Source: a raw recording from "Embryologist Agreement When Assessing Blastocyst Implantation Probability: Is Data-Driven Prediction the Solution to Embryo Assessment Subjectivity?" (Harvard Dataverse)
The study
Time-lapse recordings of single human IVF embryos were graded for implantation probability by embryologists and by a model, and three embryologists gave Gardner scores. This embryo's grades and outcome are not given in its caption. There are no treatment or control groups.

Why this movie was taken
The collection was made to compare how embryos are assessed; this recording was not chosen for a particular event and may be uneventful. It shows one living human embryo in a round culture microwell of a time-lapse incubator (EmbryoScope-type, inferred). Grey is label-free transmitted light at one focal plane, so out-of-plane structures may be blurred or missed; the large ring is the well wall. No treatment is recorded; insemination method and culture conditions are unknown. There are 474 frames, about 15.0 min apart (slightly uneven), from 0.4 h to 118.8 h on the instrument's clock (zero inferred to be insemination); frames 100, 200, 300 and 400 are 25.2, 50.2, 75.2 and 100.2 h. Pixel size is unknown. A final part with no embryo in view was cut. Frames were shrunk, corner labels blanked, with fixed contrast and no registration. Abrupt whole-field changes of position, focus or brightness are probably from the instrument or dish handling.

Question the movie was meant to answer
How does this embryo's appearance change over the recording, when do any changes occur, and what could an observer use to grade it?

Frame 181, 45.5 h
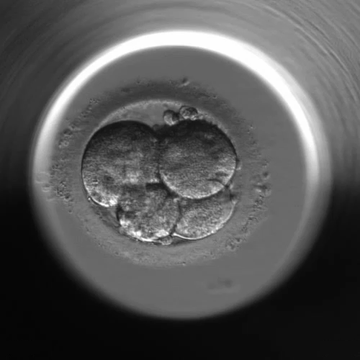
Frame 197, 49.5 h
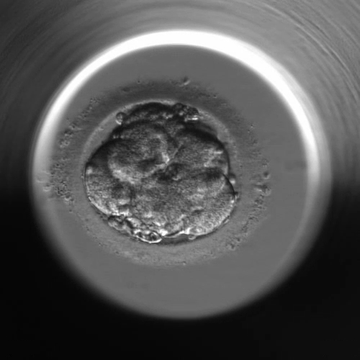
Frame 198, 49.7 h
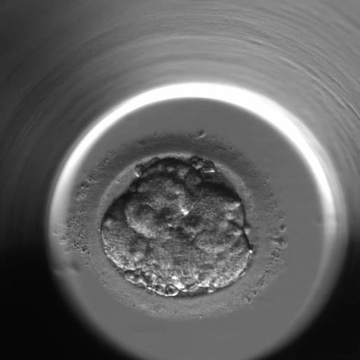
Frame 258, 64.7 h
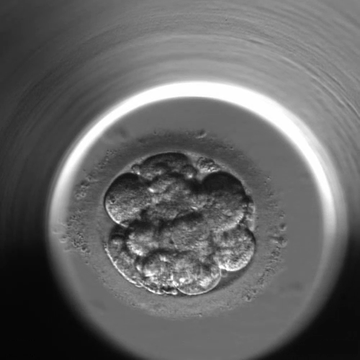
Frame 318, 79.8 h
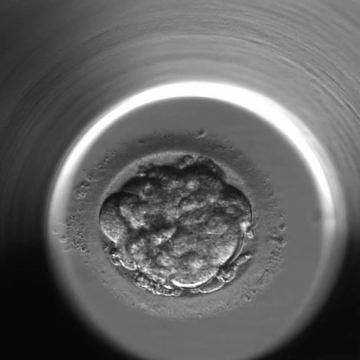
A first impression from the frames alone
A displaced blastomere may have been left out at compaction and then broken up. Seen: the daughter displaced at the third cleavage contains bright vesicle-like spots at 47.7 h. A domed cell occupies this site at 64.5-68 h. At 71.2 h, as the mass compacts, a dark crescent-shaped body with a bright inclusion lies outside it, separated by a groove. By 74.7 h this body is lower and more granular, and by 78.0 h the site holds a row of small bodies. The notes followed the other protruding cell but not this one. Inference: one branch of the early lineage may have been excluded and fragmented, so some peripheral fragments would be remnants of a late cell and not only early cytoplasmic blebs. Known: excluded blastomeres are described in human embryos and have been discussed as a route for losing abnormal cells. Continuity from 47.7 to 64.5 h is not established here, and the cell may instead have been drawn into the mass.

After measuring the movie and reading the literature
Protruding embryo cell retreats, reappears; fragments came earlier
In this one human embryo a bulging cell was left outside as the other cells packed together, but a smooth bulge was back at the same place within about two hours and a row of small fragments had lain there about ten hours earlier, so the movie does not establish that the cell broke up.

The claim that would matter, that one early cell was left out and then broke up, needs that cell to be followed from 47 to 80 h and its volume measured. Tracking lost it during the cleavage at 61.7-63.7 h, and the tracker's control also slipped. Volume and nuclei could not be read at one focal plane. What follows concerns one event in one embryo.

One daughter of the third cleavage bulges under the zona at 46.5-47 h and carries bright spots. A dome touches the zona at 64.7-71 h. At 71.7 h the other cells form a smooth ball with the dome outside it across a groove. At 73-74.7 h it is a low granular lens, and at about 78 h small bodies lie there. The first reader's stills were described correctly, and drift is at most 0.7 px in the frames tested.

The intervening frames add three facts. First, by eye, four or five bodies already line the site at 61.5-62.5 h, against two or three at 80-83 h. Second, the spotted dome shrinks beneath a cap of bodies at 59-62 h, and a smoother dome rises at 63.5-64 h during a wave of divisions, so the two domes may be different cells. Third, the body recovers: zona-to-outline distance is about 0 px up to 71 h, 11.8 at 73.7 h and 3-4 by about 75.7 h, with a broad dome in 6 of 6 frames from 299 to 304. The neighbouring outline changes in the same interval.

Against this reading, the recovery is transient (10.3 px again at 320), and free bodies increase between frames 298 and 312. Some material may have been released then.

My explanation (inference, about 60%) is temporary exclusion, decompaction, and covering of the site by the morula, with older fragments lying against the cell. Fragmentation at compaction remains possible (about 20%). Overlap in depth could create apparent inclusions or volume loss, but would not by itself make the outline fall and rise. A full blastocyst forms, with no large excluded cell visible at the upper edge.

Exclusion followed by break-up was seen in 0 of 3 other movies, in sampled frames; CDYK_1028 shows domes leaving a compacted mass, BDQW_578 takes in late outside cells, and GCNX_867 cannot test it.

The nearest paper opened, PMC9883889, reports decompaction with re-compaction in 59.8% of 281 morulae and classes of excluded cells. Debris and excluded cells with abnormal chromosomes are also in print. The source paper was not found. Only a single-embryo time course is left, and interest is low.

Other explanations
For the events after 71 h:
1. Excluded blastomere fragments at or just after compaction (first reader), about 20%. For: groove, shrinkage, granularity at 284-298, more free bodies at 305-312 than at 294-298. Against: broad dome back in 6 of 6 frames 299-304; a larger row (about 4-5) already at 245-249.
2. The granular lens is only old fragments squeezed between cells, the dome having been drawn in, about 17%. For: round bodies along the inner edge of the dome at 259-263; fine granularity at 296. Against: a smooth dark upper edge persists in 284-298.
3. Focus, drift or display artefact, under 3%. Against: shifts 0.7 px or less, sharp zona debris.
Separate question, compatible with any of these: substantial shedding by the spotted cell earlier, at 59-62.5 h, before compaction, about 35%. For: the dome shrinks as a row of bodies appears and a fresh dome follows. Against: it may have sunk out of focus or moved inward, and it could not be tracked through the cleavage.
Could the raw-data processing produce it? Single focal plane: yes, for apparent volume loss, inclusions and 'inside' versus 'behind', since bodies at different depths overlap. Fixed contrast, compression and shrinking could blur small bodies but would not make the dome fall and rise. There is no time averaging; the first reader's selected stills did hide the recovery at 299-304 and the row at 245-249.

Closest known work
Nearest: PMC9883889 (opened): time-lapse classes of excluded and extruded cells; 59.8% (168 of 281) of morulae decompact and re-compact. Same: a cell outside the first compaction, then decompaction and re-compaction; it also says irregularly dividing cells 'may end up fragmenting, becoming excluded'. Differs: cohort statistics; in the passages read, no single-cell contour was followed. What is left as new: only the frame-by-frame course in one embryo.
PMC7539487 (opened): 112 of 175 blastocysts expel debris or fragments; 7 of 11 blastocyst-debris pairs discordant. Same idea of elimination; it has genetics, and the cells were not followed back in the passages read.
PMC5575028 (opened): cells not incorporated at compaction stay on the blastocyst surface, with reduced chromosome sets. Differs: no such cell is visible here at the upper edge.
PMC11092204 (opened): review; fragments can be internalised (citing Hardarson 2002), and irregular division can cause fragmentation and exclusion.
PMC10310642 and PMC8356461 (not opened): arrested cells or debris expelled from blastocysts.

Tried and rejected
Local-variance segmentation of the perivitelline space picked smooth cell patches. The automatic outline-bump counter missed the visible row at 245-249 (mean 1.0 bump at 245-252, against 1.4-1.8 at 306-315) and is not used; its numbers do not support my earlier-row argument, which rests on counts by eye. Template tracking lost the spotted body at 246-254 and its polar-body control slipped. Kymographs show the drop and recovery but cannot identify cells. Outline depth follows the outermost dark edge, fragments included, so it reports contour and not volume.

